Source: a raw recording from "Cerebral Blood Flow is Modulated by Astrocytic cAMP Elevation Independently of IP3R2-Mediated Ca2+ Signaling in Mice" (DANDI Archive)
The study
Astrocytes wrap the brain's blood vessels. The authors ask whether a rise in astrocyte cAMP changes vessel diameter, and whether that needs calcium release through the IP3 receptor type 2. A light-driven cAMP-making enzyme (bPAC) was used in mouse cortical astrocytes; control mice, IP3R2 knockouts, startle and whisker stimulation serve as comparisons.

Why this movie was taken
It is one of several whisker-stimulation recordings in control-group mice, and was not chosen for what it shows. Male C57BL/6j, 12 weeks, ketamine-xylazine anaesthesia, 2 min of whisker stimulation; its start time is not stored. Somatosensory cortex from above, one-photon macroscope, 5 raw frames/s. Albumin-mScarlet labels blood plasma, so surface vessels are bright. Left: fluorescence. Right: smoothed change from the first 20 s (grey none, white brighter, black dimmer; ±6.8%). Bright lines along both walls mean widening, dark lines narrowing; one bright and one dark wall means movement. Slow, even brightening of all vessels can come from background bleaching. Each of 160 frames averages 10 raw frames (2 s), 0 to 318 s. Small sideways shifts were corrected and broad brightness changes divided out; focus changes were not corrected. Scale not recorded; orientation may be rotated or mirrored.

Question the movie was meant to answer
Do surface vessels change in diameter or brightness during the recording, and if so which ones, when, and for how long?

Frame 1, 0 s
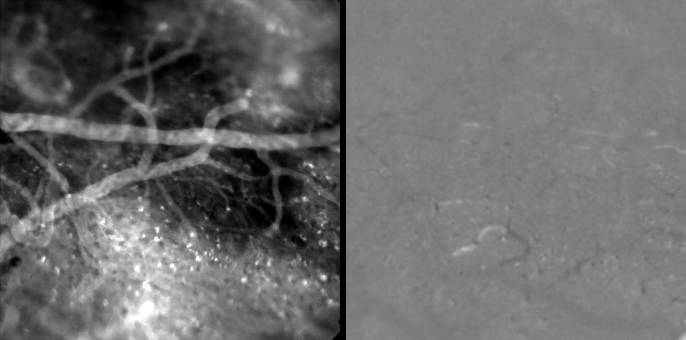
The surface vessels of somatosensory cortex are seen here through their plasma, filled with albumin-mScarlet. A long trunk of nearly even calibre crosses an oblique, branching vessel, with finer branches between them; artery and vein cannot be assigned securely from this frame. In pial arterioles, ringed smooth muscle sets diameter, relaxing to lower resistance and raise flow, whereas veins change calibre more passively. Whisker input normally excites barrel cortex neurons, whose signals, with contributions from interneurons, endothelium and perhaps astrocyte endfeet, dilate the feeding arterioles within seconds. Neurons and astrocytes are unlabelled, so only the vascular output is visible. This control recording tests that natural response, for comparison with driving astrocyte cAMP directly.

The network is near its resting state, as expected because this frame belongs to its own 20 s reference. Faint bright lines along parts of both walls of the long trunk suggest it is marginally wider now than its early average, perhaps through spontaneous vasomotion. Below the oblique vessel, one thin curved path is bright along one stretch and dark along the next. This is probably a small vessel whose plasma and red-cell content shifts along its length, rather than a change in diameter. Whether stimulation has begun is unknown.

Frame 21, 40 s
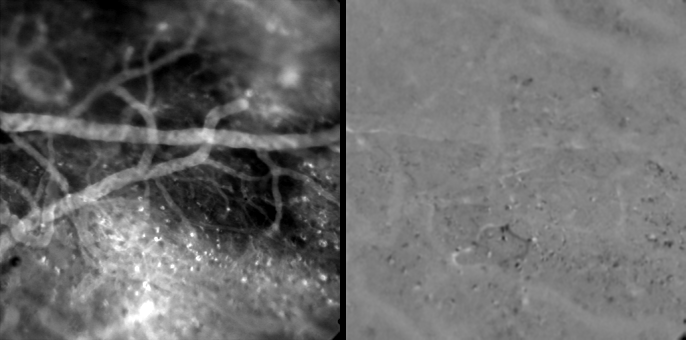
The long trunk and its side branches form an arteriolar tree undergoing spontaneous vasomotion, with no sustained dilation yet. Dark lines along both trunk walls and its descending branches show joint narrowing of about 1–2% at 6–8 s. The tree then widens along both walls by a similar amount at 16–20 s, narrows again at 22–24 s and widens more weakly around 34–36 s. By 40 s little calibre change remains, and a mainly one-sided line along the trunk fits slight movement better. The oblique vessel shows no matching wall changes, so it is probably a vein, which refines my earlier caution about identity. Swings roughly 16 s apart, near 0.06 Hz, fit rhythmic smooth-muscle tone; spontaneous vasomotion of cortical surface vessels is usually put near 0.1 Hz (PMC11023696).

In the thin curved vessel, bright and dark stretches swap by 8 s, swap back by 26 s and weaken by 40 s, supporting shifting plasma and red-cell content. The faint, broad vessel brightening could be background bleaching. No whisker-evoked response can be identified.

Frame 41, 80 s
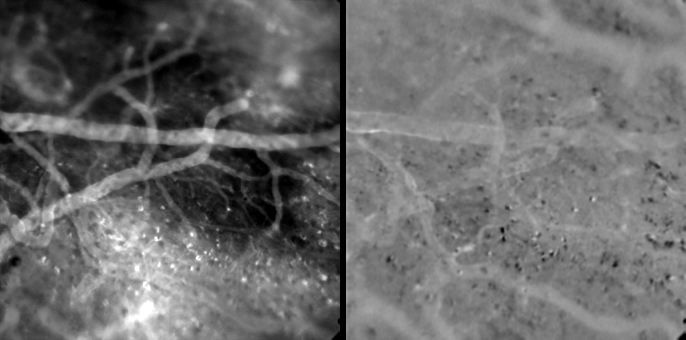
The arteriolar tree passes through one more vasomotion cycle and then begins a clear dilation. At 44–46 s both walls of the long trunk move outward, widening it about 2%, with fainter widening in its branches; most of this is gone by 50–54 s, as smooth muscle recontracts.

From about 64 s, and clearly by 70 s, the half of the trunk that sends a thin branch toward the oblique vessel widens again, by 2–3%, and that branch widens by about 3%. It holds this width to 80 s. The lower wall moves farther than the upper, but both move outward while the neighbouring tissue shifts much less, so movement alone does not explain it. The trunk's other half hardly changes, so the relaxation is local. It looks like smooth muscle answering local cortical activity, probably the start of whisker stimulation; in recordings of this series from three other mice, arterioles begin to widen at similar times.

The branch crossing the trunk joins the oblique vessel and does not share the trunk's swings, so both are probably veins; their calibre changes by about 1% at most. Brightening of blurred vessels elsewhere fits background bleaching.

The thin curved vessel keeps one bright stretch for most of the interval, fading briefly near 76–78 s, possibly from slowed or uneven red-cell passage.

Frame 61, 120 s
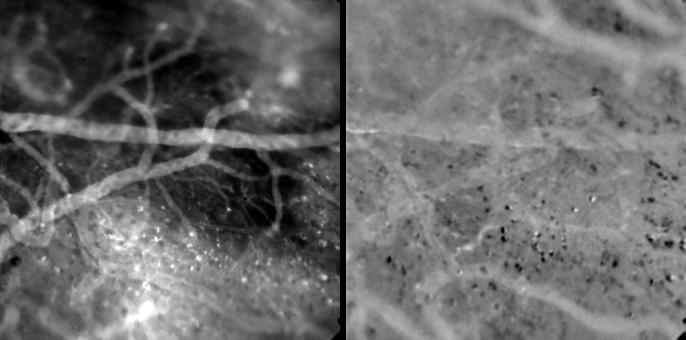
The dilation is sustained. The half of the trunk that widened at 70 s reaches its peak near 80 s, about 2.5% above its early width, and stays roughly 2% wider through 120 s. Both walls remain displaced outward, the lower one more, which gives the persistent bright line on that side; a small drift may add to it. The thin branch toward the oblique vein also stays about 2% wider, while the trunk's other half stays within about 1% of baseline. Smooth muscle has therefore relaxed quickly and then settled at a slightly lower level. Under anaesthesia, arteriole responses to long sensory stimulation typically consist of an initial rise and then a plateau (PMC9780254), and this course fits that description, although the stimulus itself is not recorded here.

The oblique vein is at most 1–2% wider, close to what can be measured, and could be slightly distended by extra inflow. The branch crossing the trunk, which drains into it, brightens across its width rather than along its walls. The blurred vessels brighten slowly and evenly, as background bleaching predicts.

In the thin curved vessel, brightness dips in its curved part around 94–100 s, then extends along most of its length by 120 s. Its plasma fraction has probably risen, perhaps because fewer red cells are entering.

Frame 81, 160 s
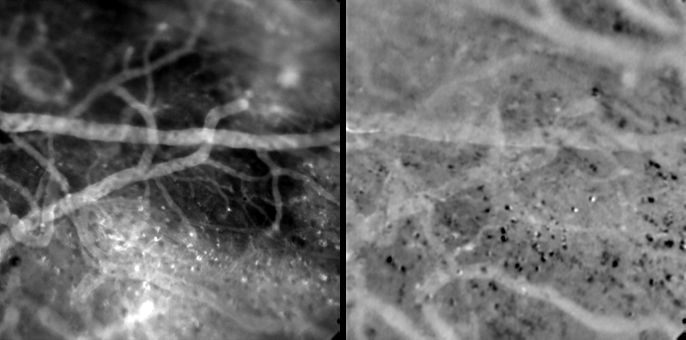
The arteriolar dilation holds. The responding half of the long trunk stays about 2% wider than at the start from 120 to 160 s, with both walls still slightly outward and the lower one more so, and its other half stays near baseline. Smooth muscle is keeping to a steady, lower tone rather than relaxing further or escaping back. The tree's vasomotion is also quieter: calibre swings are about half as large as in the first minute. A sustained dilator drive could hold the muscle away from its usual rhythm, but that is a guess. If this is the response to whisker stimulation, stimulation is probably still running.

The oblique vein is at most 1–2% wider and shows no swings of its own. The slow, even brightening of the blurred vessels continues, as expected from background bleaching.

The smallest vessels remain the most changeable. In the thin curved vessel, the lower stretch is bright at 134 s, fades to or below baseline at 144–146 s while the upper curve stays faintly visible, and returns at 154 s. A neighbouring fine vessel brightens only around 144–146 s. This is probably uneven red-cell passage, with plasma-rich gaps at changing positions, so the persistent plasma rise I proposed at 120 s now looks unlikely.

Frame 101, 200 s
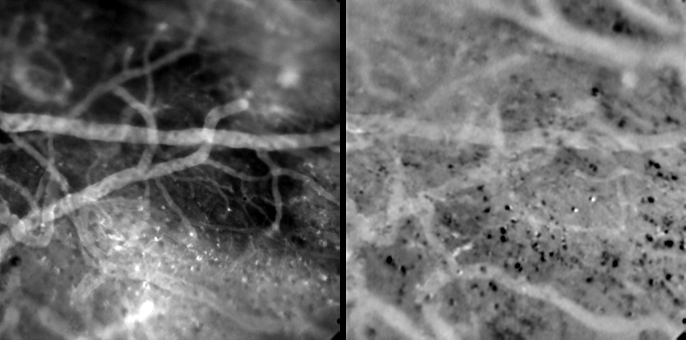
The arteriolar dilation ends. The responding half of the long trunk is still nearly 2% wide of baseline at 160–168 s, eases to about 1–1.5% by 170–188 s and is back at its early width from about 190 s. Both walls move inward, leaving fine dark lines along both sides compared with the previous minute, and the trunk's other arteriolar branches narrow too. Smooth muscle has regained its tone, and a simple shift of the trunk would not draw both walls together.

The widening began at about 64–70 s, so it lasted close to 2 min, the length of the whisker stimulation. In four other whisker recordings of this series, arterioles also narrow between about 178 and 192 s. The dilation is therefore probably the functional hyperaemia evoked by a stimulus running from roughly 60 to 180 s, although the stimulus is not marked. It was small; ketamine-xylazine may have damped the cortical drive.

The oblique vein loses at most about half a percent of its width, and even brightening elsewhere still fits background bleaching.

The thin curved vessel brightens along its length at 172–174 s and dims at 180 s. Afterwards mainly its lower stretch recovers, at 186 and 194–196 s, while the upper curve stays dimmer and the arc beyond it brightens slightly. Red cells may be taking a different route as arteriolar tone returns.

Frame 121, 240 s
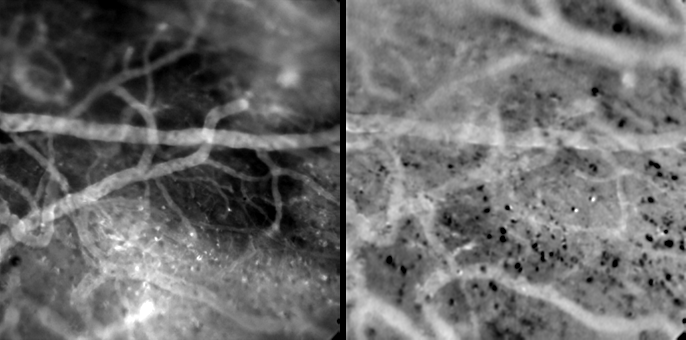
The arteriolar tree is back at its resting calibre, with ordinary vasomotion riding on it. Between 200 and 240 s the long trunk's average width stays within about half a percent of its early value in the half that had dilated. There is no second dilation and no clear undershoot. Its two walls now drift slowly in the same direction, so the patchy line on the lower wall by 240 s is movement, not smooth-muscle relaxation.

The tree narrows briefly by about 1% near 214 s and again near 228–230 s, widening in between. The descending branch on the far side of the vein follows this: it is brighter at 208–212 and 220 s and dimmer near 228 s. Its fluctuations are therefore mostly calibre swings shared with the trunk, as expected of coupled smooth muscle, on top of the slow brightening that background bleaching gives all vessels. The thin branch toward the oblique vein also brightens slightly by 240 s. The vein shows no matching wall changes.

The thin curved vessel dims at 206–208 s and partly recovers by 220 s. Its signal is then confined mainly to its short lower stretch, while the upper curve stays dark. Red cells probably now fill that curve more densely, or one route through this small network carries less plasma.

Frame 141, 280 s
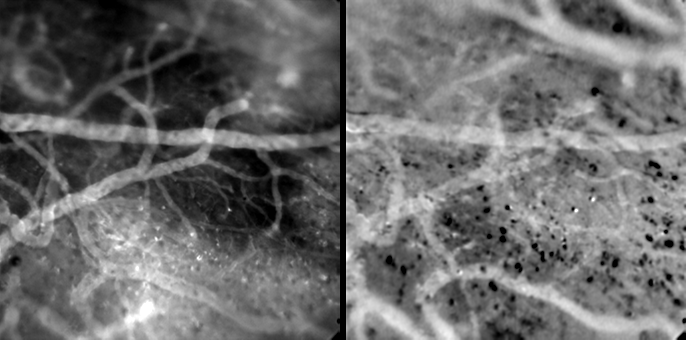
The arteriolar tree keeps swinging about its resting calibre, without a new sustained dilation. The trunk half that dilated earlier widens by about 1.5% around 250–258 s and then returns within about half a percent of baseline; its other half widens about 1.5% at 272–274 s and is slightly narrow at 280 s. The descending branch on the far side of the vein is bright at 272 s and fades by 276–280 s in step with this. Bleaching cannot reverse, so its fading is best read as smooth muscle regaining tone within one vasomotion cycle rather than as a separate event. Apart from a brief spot at 266 s, the trunk's lower-wall line adds nothing beyond slow movement.

The oblique vein brightens gently along its length, most clearly from about 266 s, but without paired wall lines. Its contrast is probably still rising through background bleaching rather than passive distension, although a small fall in red-cell fraction is possible.

In the thin curved vessel, only the short lower stretch stays bright, until about 260 s, and then falls to baseline; the upper curve remains dark. Red-cell content has shifted again. Some 90 s after the dilation ended, the tree shows neither a rebound constriction nor a delayed second response.

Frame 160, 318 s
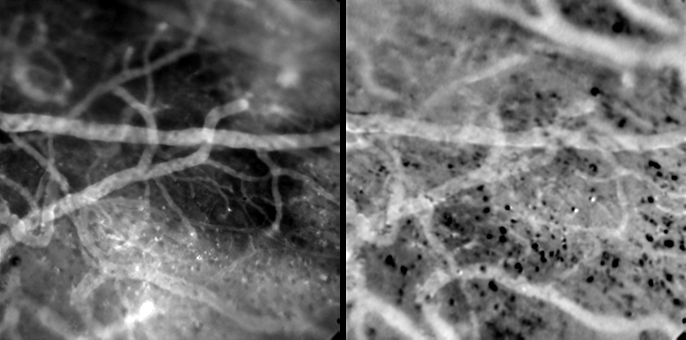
The arteriolar tree ends the recording at about its resting calibre, still in vasomotion. Parts of it widen by about 1% at 288–292 s, narrow by about 1% near 302 s and widen again from about 308 s, reaching 1–2% in the non-responding half of the trunk at 316 s. The descending branch beyond the vein is bright again by 318 s in the same rhythm, which supports a calibre cycle for its fading at 280 s. The long trunk and oblique vein also brighten slightly across their full width, best explained by background bleaching, and the patchy lower-wall line by slow movement.

The smallest vessels still flicker. The short lower stretch of the thin curved vessel falls well below baseline at 292–302 s, brightens at 304–306 s, dips at 308 s, is bright at 310–316 s and dims by 318 s; a fine vessel nearby brightens around 298–300 s. Plasma-rich gaps between red cells probably cause this.

Overall, one event stands out from vasomotion: the 2–3% dilation of one half of the trunk and its thin branch from about 66 to 185 s. Its length matches the 2 min of stimulation, so it was probably the evoked response, although the stimulus time is not marked.

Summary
Pial arterioles set resistance through ringed smooth muscle, and barrel-cortex activity normally relaxes it; veins follow more passively. Only plasma is labelled here, so neuronal and astrocyte activity must be inferred. The long trunk and its branches swing together along both walls, near 0.05–0.08 Hz, as an arteriolar tree in vasomotion does; the oblique vessel and the branch that crosses the trunk to join it do not, and are probably veins. Early swings narrowed the trunk at 6–8 s and widened it at 16–20 and 44–46 s by 1–2%. From about 64–70 s one half of the trunk and its thin branch dilated by 2–3%, held about 2% to 170 s, and returned to baseline by 190 s. This is probably functional hyperaemia: in three other mice arterioles widened at about 70–76 s, and in four other recordings they narrowed at about 178–192 s, which puts the 2 min stimulus near 60–180 s. The rise followed by a plateau fits reports under anaesthesia (PMC9780254). The rest of the trunk stayed near baseline, so the response was local. Vessels brightened gradually, best explained by bleaching of stationary tissue fluorescence while circulation renewed the plasma.

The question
Yes, a surface arteriole changes diameter. Half of the long trunk was 2–3% wider at 70–88 s, about 2% wider until about 170 s and back to its early width from 190 s; its thin branch toward the vein followed, more variably. Both walls moved outward and later inward, by more than the nearby tissue moved, so this was not movement alone. Brief vasomotion of 1–2% occurred before and after. The veins changed by no more than about 1–2%, near the measuring limit, and not clearly in time with the arteriole. Brightness rose slowly in nearly all vessels to 318 s, probably relative to bleaching background, and thin vessels fluctuated over seconds. The stimulus time is inferred from duration and from other recordings, focus was uncorrected, and the cells driving the dilation cannot be identified here.

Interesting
1. Bright tissue spots fade gradually: about a tenth lose over 20% of their contrast by 80 s and over two-fifths by the end, while about a quarter brighten. They could be autofluorescent deposits, cells holding albumin, or aggregates of the label, as seen on the brain surface with another fluorescent albumin (PMC12698288). Imaging unlabelled mice, macrophage markers and recovery after a dark interval would test this.

2. The thin curved vessel below the oblique one redistributes its signal repeatedly. Its upper curve dims after about 180 s and stays dark, while the arc beyond it brightens, near the end of the dilation. Red-cell rerouting, brief stalls or focus shifts could do this; confidence is moderate for red cells and low for a link to arteriolar tone. Fast line scans with labelled red cells would decide.

3. Vasomotion of the trunk was about half as large during the dilation as in the first minute, and partly recovered afterward. Sustained dilator drive may hold smooth muscle away from its rhythm, or the rhythm may wander by itself; confidence is low. Repeated trials with marked stimuli and unstimulated recordings of equal length would test this.

